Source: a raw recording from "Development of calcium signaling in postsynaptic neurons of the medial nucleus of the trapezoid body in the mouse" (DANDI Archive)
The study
The MNTB is an auditory brainstem relay of glycinergic neurons, each driven by a giant glutamatergic synapse, the calyx of Held. The authors imaged calcium in brainstem slices from mice aged one day to three weeks, spanning hearing onset (about day 12), while giving transmitter receptor agonists or trains of electrical stimuli.

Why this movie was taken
It is one of many raw recordings, collected to compare calcium signalling across ages; nobody chose it for what it shows, and it may be uneventful. The slice is from a male mouse at postnatal day 7, with electrical stimulation at 100 Hz; 50 and 10 Hz movies were made in the same session. Left: widefield GCaMP fluorescence (brighter when calcium rises), fixed contrast, no bleaching correction. Right: dF/F against each pixel's running 40 s median, linear trend removed, lightly smoothed; dark grey is no change, black -20.7%, white +62.1%. Slow or sustained changes are weakened there; paired light and dark edges suggest movement, and bands or uniform shifts may be optical. The clip runs 0 to 192.7 s, 97 frames about 2 s apart (every second raw frame, 31-223 of 240; pixels binned 4x4). Motion is uncorrected. Stimulus times and spatial scale are not recorded.

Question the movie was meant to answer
Does calcium in MNTB cells change around 100 Hz stimulation at this age, and if so in which cells, when and for how long?

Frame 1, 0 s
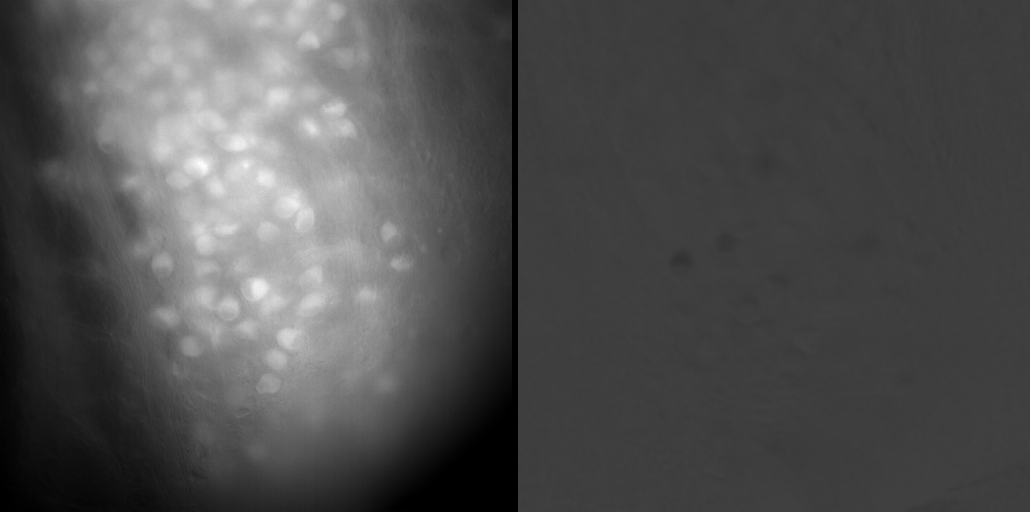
The MNTB principal neurons, packed as round somata in a band through the slice, appear to be near resting calcium, with no coordinated response under way. In the intact brainstem, globular bushy cells of the opposite cochlear nucleus send axons across the midline, and each ends as a calyx of Held on one principal neuron, which turns that excitation into glycinergic inhibition of other auditory nuclei. At postnatal day 7, before hearing onset, calyces are known to be still maturing, and NMDA receptors are prominent alongside AMPA receptors. A 100 Hz train should therefore let calcium in through NMDA receptors and through voltage-gated channels opened by depolarization and spikes; pumps, exchangers and internal stores then clear it. The test is which cells follow such a train, and how long their calcium outlasts it.

GCaMP brightness differs from soma to soma, which could reflect expression, depth or resting calcium. Some somata show a bright rim around a dimmer centre, probably cytoplasm around a nucleus that excludes the sensor, while a few are filled more evenly. The dF/F is nearly flat; a few somata sit slightly below their own running median, so they may be brighter at other times in that window.

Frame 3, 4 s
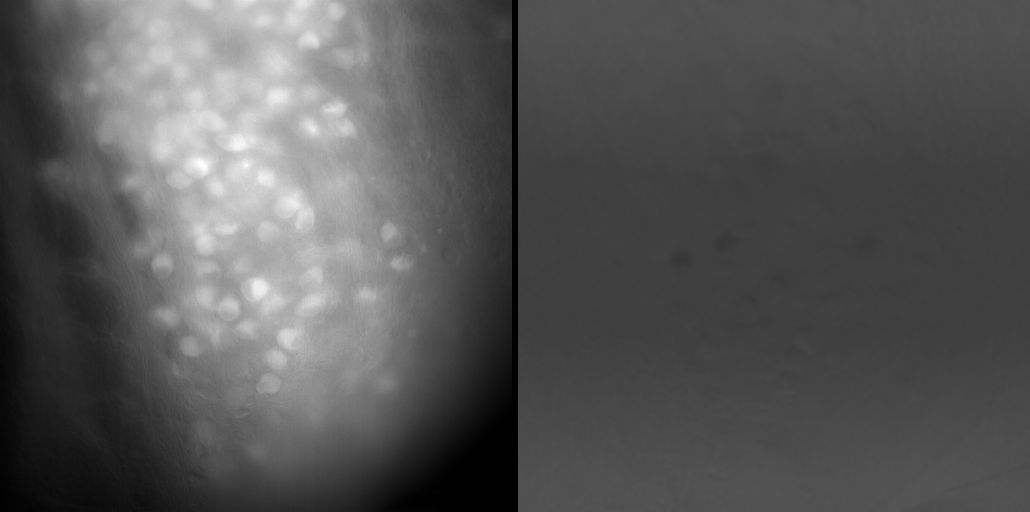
The principal neurons stay near resting calcium: no soma rises above its neighbours through 4 s, so there is still no sign of a train driving the calyces. The dF/F lifts slightly at 4 s, but in broad bands across the full width at the two ends of the field, over cell-rich and cell-poor tissue alike, with the middle of the nucleus spared. Synaptic calcium entry should instead follow individual somata or the course of their input fibres, so this is most likely a brief change in illumination or camera exposure, not neuropil activity.

The same few somata remain below their running medians in all three frames. That steadiness argues against frame noise and fits cells that will be brighter later in the window, whether from stimulation or spontaneous activity, although a slow focus drift could do the same. Their neighbours show no such offset, so whatever raises them is probably specific to those cells.

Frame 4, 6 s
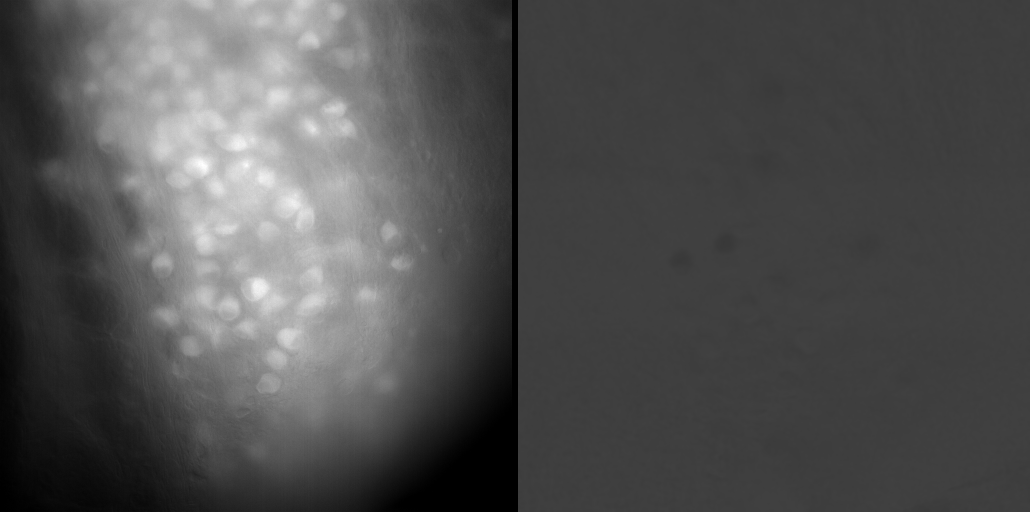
The principal neurons show no shared response through 6 s, so nothing yet suggests that the calyces are being driven. The lift at the two ends of the field has gone within one 2 s step and left no brighter somata behind. GCaMP could decay nearly that fast after a brief calcium rise, so speed alone does not settle the matter, but the bands' indifference to cells and fibres still makes an optical cause the better reading.

The neighbouring pair near the middle of the nucleus still sits slightly below its running medians now that the background is even, but both cells are already climbing: one has brightened by about 3% and the other by nearly 2% relative to surrounding tissue since 0 s. Their deficit is therefore independent of the banding, remains local to those cells, and marks the start of a slow rise, probably of calcium, rather than a fixed offset.

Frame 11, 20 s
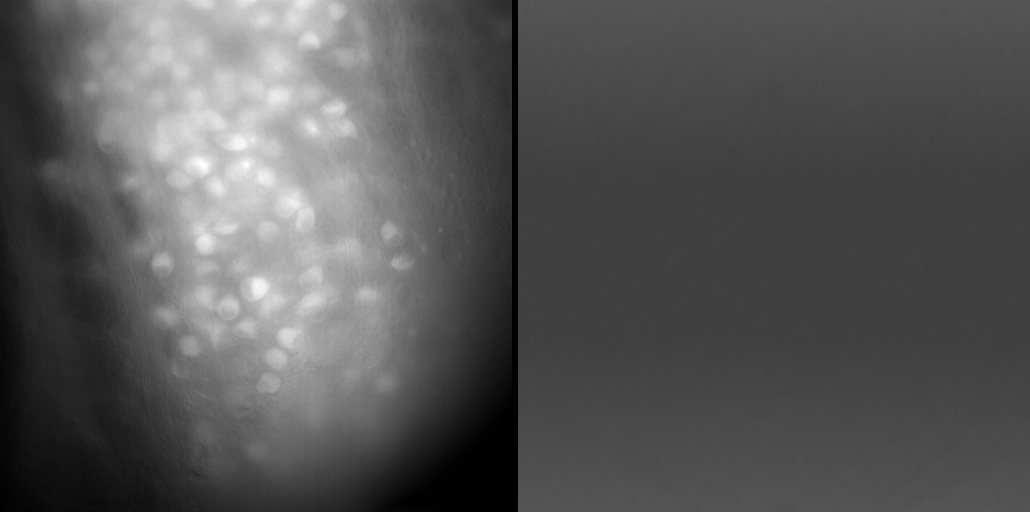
The principal neurons still show no train-like response through 20 s: no group of somata rises together. Instead single neurons brighten slowly, each on its own schedule. In the neighbouring pair near the middle of the nucleus, one soma gains about 6% over its surroundings and levels off by about 18 s, while the other gains 7% and is still finishing. A soma higher in the nucleus starts later, near 12 s, and is about halfway up by 20 s. Their return to the running median in dF/F is the visible part of these rises.

The staggered timing does not fit a shared 100 Hz input, and neighbours a soma's width away stay flat, which argues against movement or focus. Each rise probably reflects a slow gain in that cell's calcium, from spontaneous firing, stores or weakening clearance, though sensor accumulation is possible.

The lift at both ends of the field returns at 20 s, again ignoring cells and fibres. Its recurrence without any somatic response strengthens the optical reading.

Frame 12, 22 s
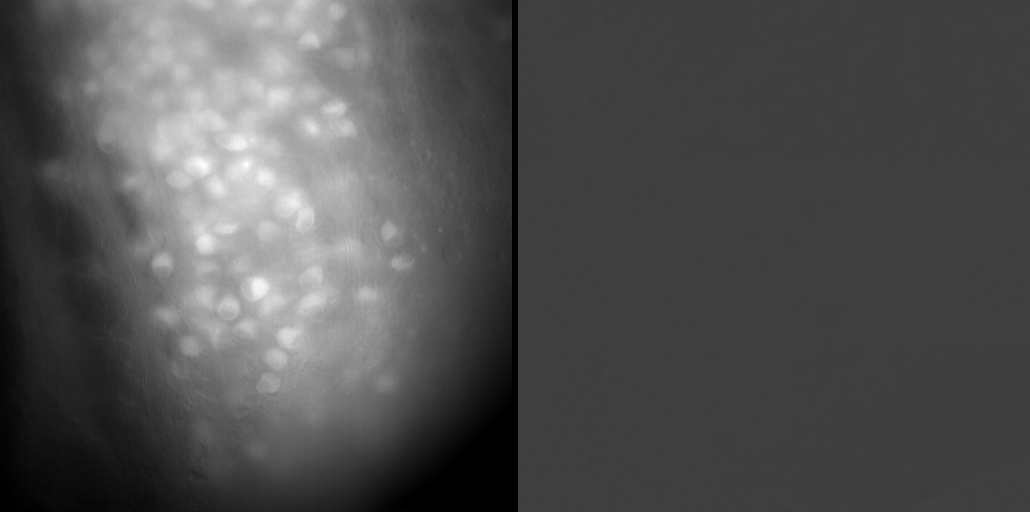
The principal neurons show no shared calcium rise through 22 s, but the slow single-cell rises continue. The later cell of the mid-nucleus pair has now levelled off about 7% above its starting brightness relative to its surroundings, and the soma higher in the nucleus is still climbing. The dF/F is almost uniform because the running median has taken up the new levels, so its flatness does not mean that these cells returned to rest.

The lift at the two ends of the field has vanished within one 2 s step, as it did after 4 s, leaving no brighter somata or input fibres behind. That repeat fits an optical flicker better than a synaptic event.

Either the 100 Hz train has not yet been delivered, or it has not recruited the axons feeding these calyces strongly enough to register. A very brief, weak response could also fall between sampled frames.

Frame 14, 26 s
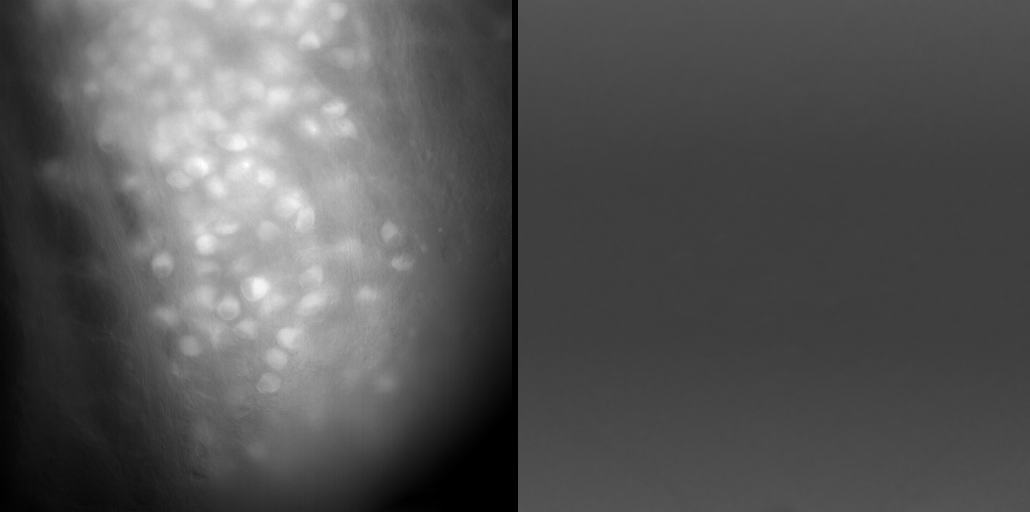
The principal neurons show no shared response through 26 s. Only the soma higher in the nucleus is still moving, gaining nearly 2% relative to its surroundings since 22 s while its neighbours stay flat, so this is the end of its own slow rise rather than recruitment.

The lift at both ends of the field returns at 26 s for a third time. It grades smoothly across principal cells, fibre tracts and nearly cell-free tissue alike, while the middle of the nucleus, where many of the sharpest somata lie, does not change. Calyx-driven calcium entry should be strongest in the somata themselves, so this still reads as a timing mismatch between illumination and camera exposure, not synaptic activity.

Its irregular recurrence, 16 s and then 6 s apart, without any somatic response gives no reason to use it as a marker of the 100 Hz train. These neurons have yet to show a detectable evoked response.

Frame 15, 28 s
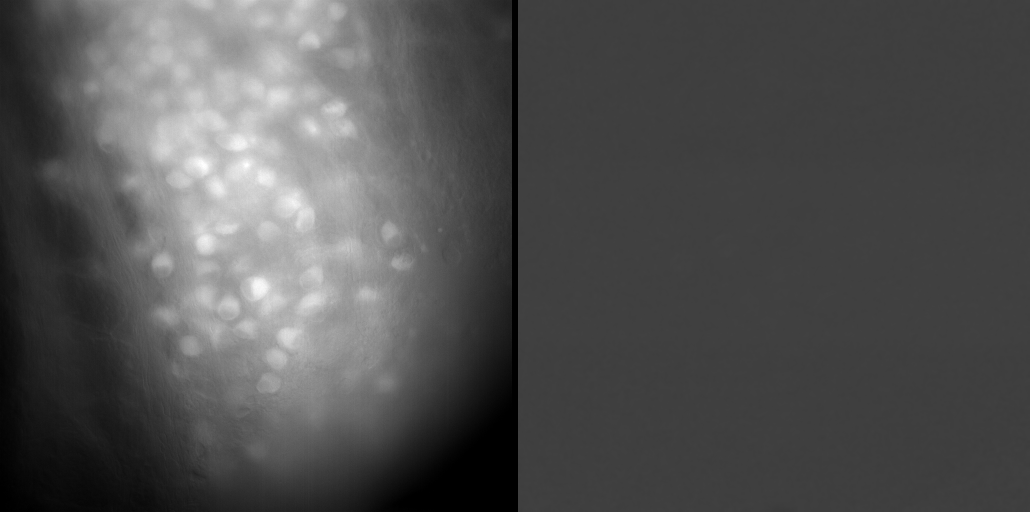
The principal neurons did not visibly change between 26 and 28 s: no soma moves by more than about half a percent, and the dF/F is flat across cells, fibre tracts and sparse tissue alike. The lift at the two ends of the field has gone within one 2 s step for the third time, again leaving no soma or input fibre brighter, so it still reads as optical.

No synchronous calyceal drive is present, but flat dF/F does not mean that every cell is at rest. Because it compares each pixel only with its own running median, it hides the three somata that have settled about 6 to 8% brighter than at 0 s relative to their surroundings and stay there. Nor does it say that resting calcium is equal or low elsewhere, since the brightest somata could simply express more GCaMP. The interval serves as a baseline against which a shared response to the train can be judged.

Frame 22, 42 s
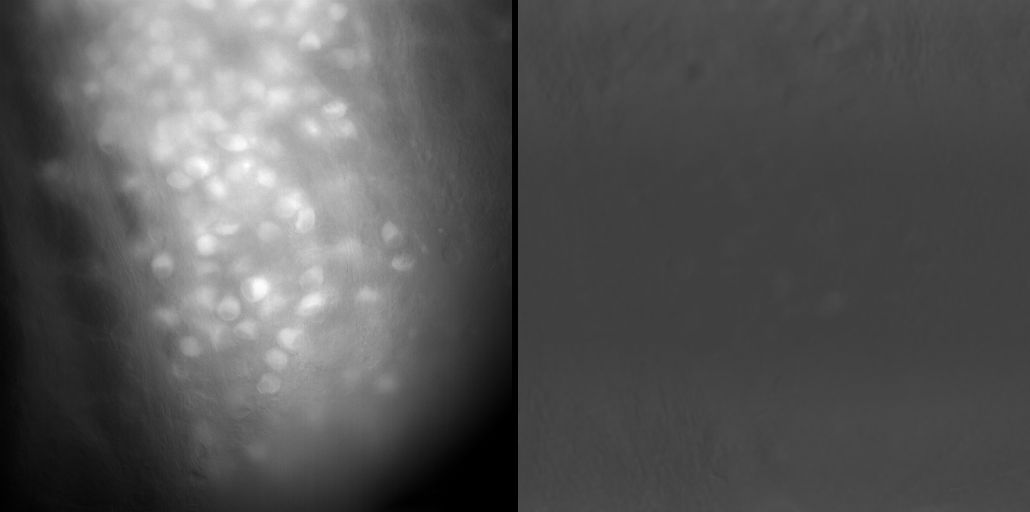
A principal neuron in the lower-middle of the nucleus, an elongated soma, brightens slowly while most of its neighbours stay flat. It begins near 26 s and is about 7% brighter relative to its surroundings by 42 s, visible in the raw fluorescence as well as in dF/F; the brightest soma beside it also rises, more faintly. These are not the pair that began below their medians, which lies further up the nucleus and keeps its own raised level. The slow rises are therefore appearing in one neuron after another.

A 100 Hz train should produce a steep, shared rise, so a climb over some 15 s in one cell is not evidence of calyceal drive. It is probably a slow gain in calcium from extra entry, store release or weaker clearance in that cell. Fine texture appears over fibres and sparse tissue, but a small tissue shift would not fill one soma and spare those around it.

The ends of the field darken at 40 s and brighten at 42 s, a reversal across cells and fibres alike that strengthens the optical reading.

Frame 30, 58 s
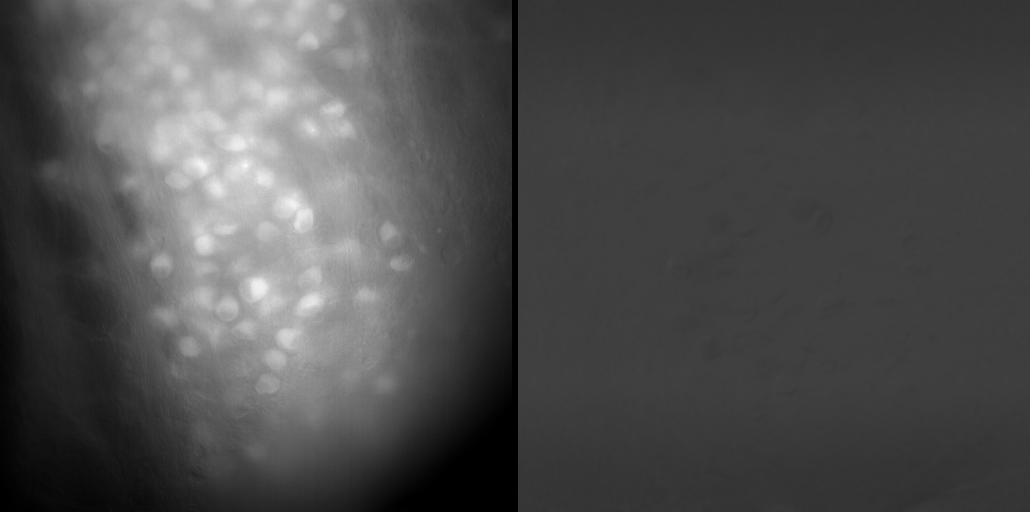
The principal neurons still show no shared calcium rise through 58 s; the slice moves while slow single-cell rises continue beneath. From 48 to 50 s many somata, scattered across the nucleus, gain paired light and dark edges, which weaken at 52 s and are nearly gone by 56 s, and the somata lie slightly displaced in the raw fluorescence. Calcium entering through a driven synapse should fill the cytoplasm rather than outline one side of each cell, so the tissue shifted a little. Cells and surrounding tissue also dim together by a few percent between about 46 and 60 s, which fits focus or light rather than calcium.

The elongated lower-middle soma returns to its running median by 56 s only because the median catches up: once movement is allowed for, it stays about 8% above its starting level relative to its surroundings. One of the bright neighbouring pair in the mid nucleus has begun to climb as well, by about 3% since 42 s. Slow calcium elevation thus outlasts the movement in these cells.

The ends of the field stay lifted to 52 s and darken at 58 s, again without regard to cells.

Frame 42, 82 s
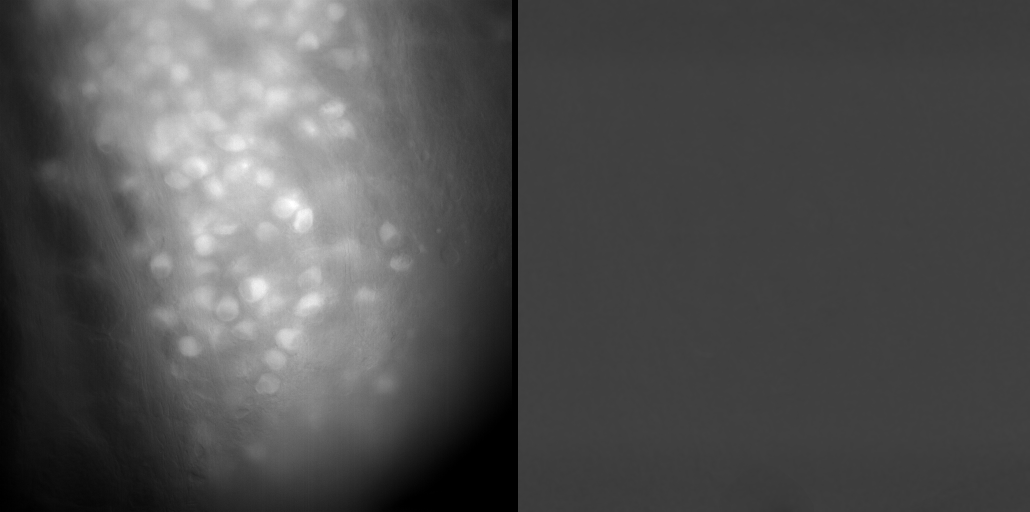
The principal neurons show no evoked rise through 82 s, but several brighten slowly and separately while the slice shifts and settles. The bright neighbouring pair in the mid nucleus gains about 3% in each cell relative to its surroundings between 58 and 82 s, and a round soma at the lower edge of the nucleus, dim until about 66 s, gains nearly 5%. The pair and the round soma also look brighter in the raw fluorescence. Each rise takes 10 to 20 s or more and spares most neighbours, so slow calcium loading in individual cells is likelier than calyceal drive.

Movement is separate from this. At 62 s and 70 s somata across the nucleus carry paired light and dark edges, fainter at 66 s and 74 s, and by 78 to 82 s cells and fibres are almost uniformly flat. Edges that come and go together fit small back-and-forth movement, perhaps from bath perfusion.

The flat dF/F hides the slow rises, because its running median follows them, but it gives a second clean baseline for a fast shared response.

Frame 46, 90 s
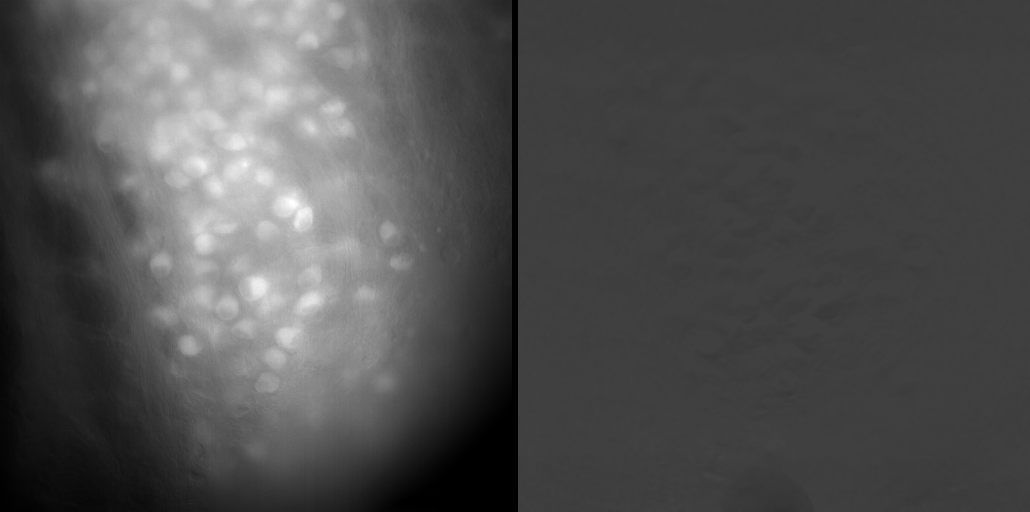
The principal neurons show no shared calcium rise through 90 s, and the slice has begun another slow shift. Deficits start faintly at 84 s and deepen to 90 s, mostly along the same side of many somata, with only weak lightening opposite, and the somata sit very slightly displaced. A calyx-driven train should brighten whole cell bodies within a frame, whereas a gradual, shared, one-sided darkening fits tissue creep. The strongest deficit, at an elongated bright soma in the lower-middle of the nucleus, follows the same course, so it probably reflects movement across a steep brightness edge rather than calcium extrusion.

One cell does change on its own: the round soma at the lower edge keeps brightening, by a further 2% or so relative to its surroundings, and a few mid-nucleus somata may be just starting to follow. This remains slow and cell by cell.

A rounded area at the lower margin darkens in dF/F from 82 s, but its raw fluorescence does not fall. It is probably produced by the running median, which draws on frames either side, and is not a calcium change.

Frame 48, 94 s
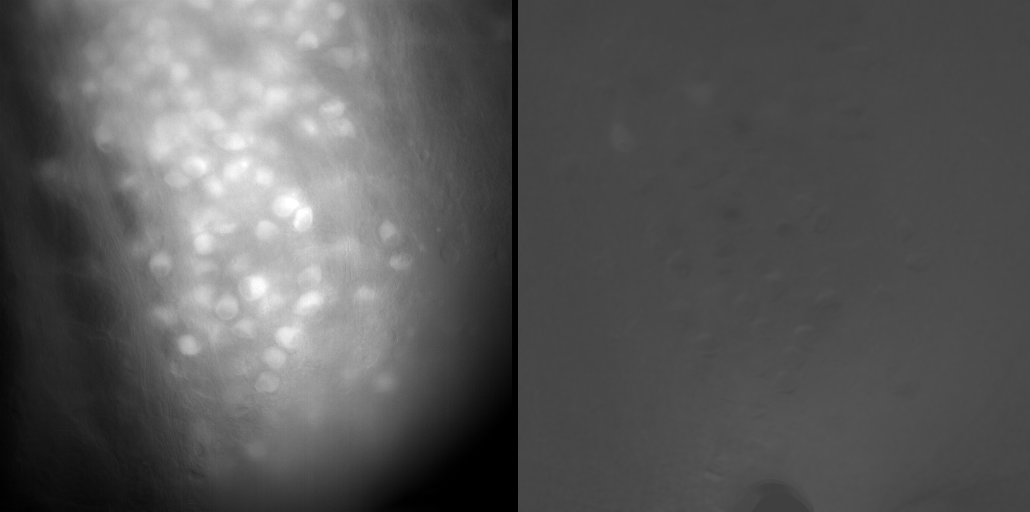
The nucleus responds: between 90 and 92 s fluorescence steps up across the whole cell group, and by 94 s it stands about 6% higher in the nucleus and 9% in the cell-poor tissue just below it, but only about 2 to 3% toward the far edges. It is much the largest and fastest shared rise so far. It differs from the optical bands by being strongest over the nucleus and its lower surround and by building across frames. In other recordings of this study, from a second P7 slice and a P14 slice, a similar rise starts at this time in the clip, so this is most likely calcium entry evoked by the 100 Hz train. No stimulus time is stored to prove it.

Two principal neurons in the upper nucleus toward its fibre-tract side fill brightly above this haze, reaching about 8 to 10%, and several mid- and lower-nucleus somata also exceed their surroundings. NMDA receptors and voltage-gated channels would be the expected routes. The haze probably sums out-of-focus cells, dendrites and fibres, so the response of each soma beneath it cannot be separated. The brightest somata rise no more than the haze around them, which makes them look low in dF/F; they probably respond weakly or not at all.

The dark area at the lower margin still has no matching fall in raw fluorescence.

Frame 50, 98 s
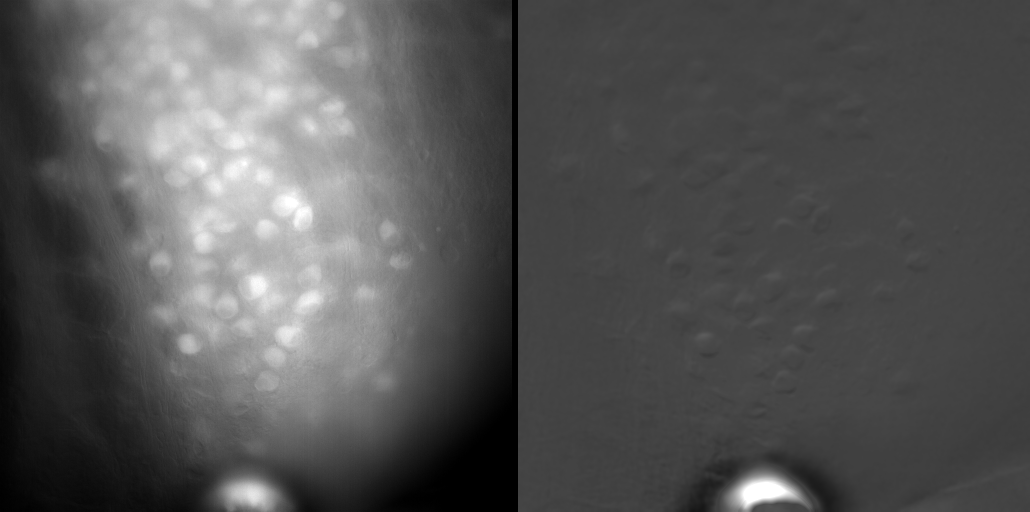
The evoked calcium rise peaks at 94 to 96 s and is already being cleared by 98 s. In the cell-poor tissue below the nucleus the lift falls from about 9% to 3% in one 2 s step, while the nucleus still holds about 5%, so decay is faster outside the cell group. The tract-side neuron peaks near 12% at 96 s and drops to about 8% by 98 s; its partner in the upper nucleus falls from about 8% to 5%. That course fits entry during a short train followed by pumping and exchange. A handful of mid- and lower-nucleus somata decline less, remaining 8 to 12% above their level just before the rise, as if their calcium outlasts the train.

A rounded body several somata wide, and brighter than any of them, enters from the lower margin at 96 s and advances by 98 s. It could be a bubble, debris or an electrode, and is not a neuron filling with calcium. The haze began two frames before it came into view and falls while it brightens, so it is not stray light from the body. Somata gain light edges on the side away from the body and dark edges facing it, as if pushed, and this movement overlaps the decay in dF/F.

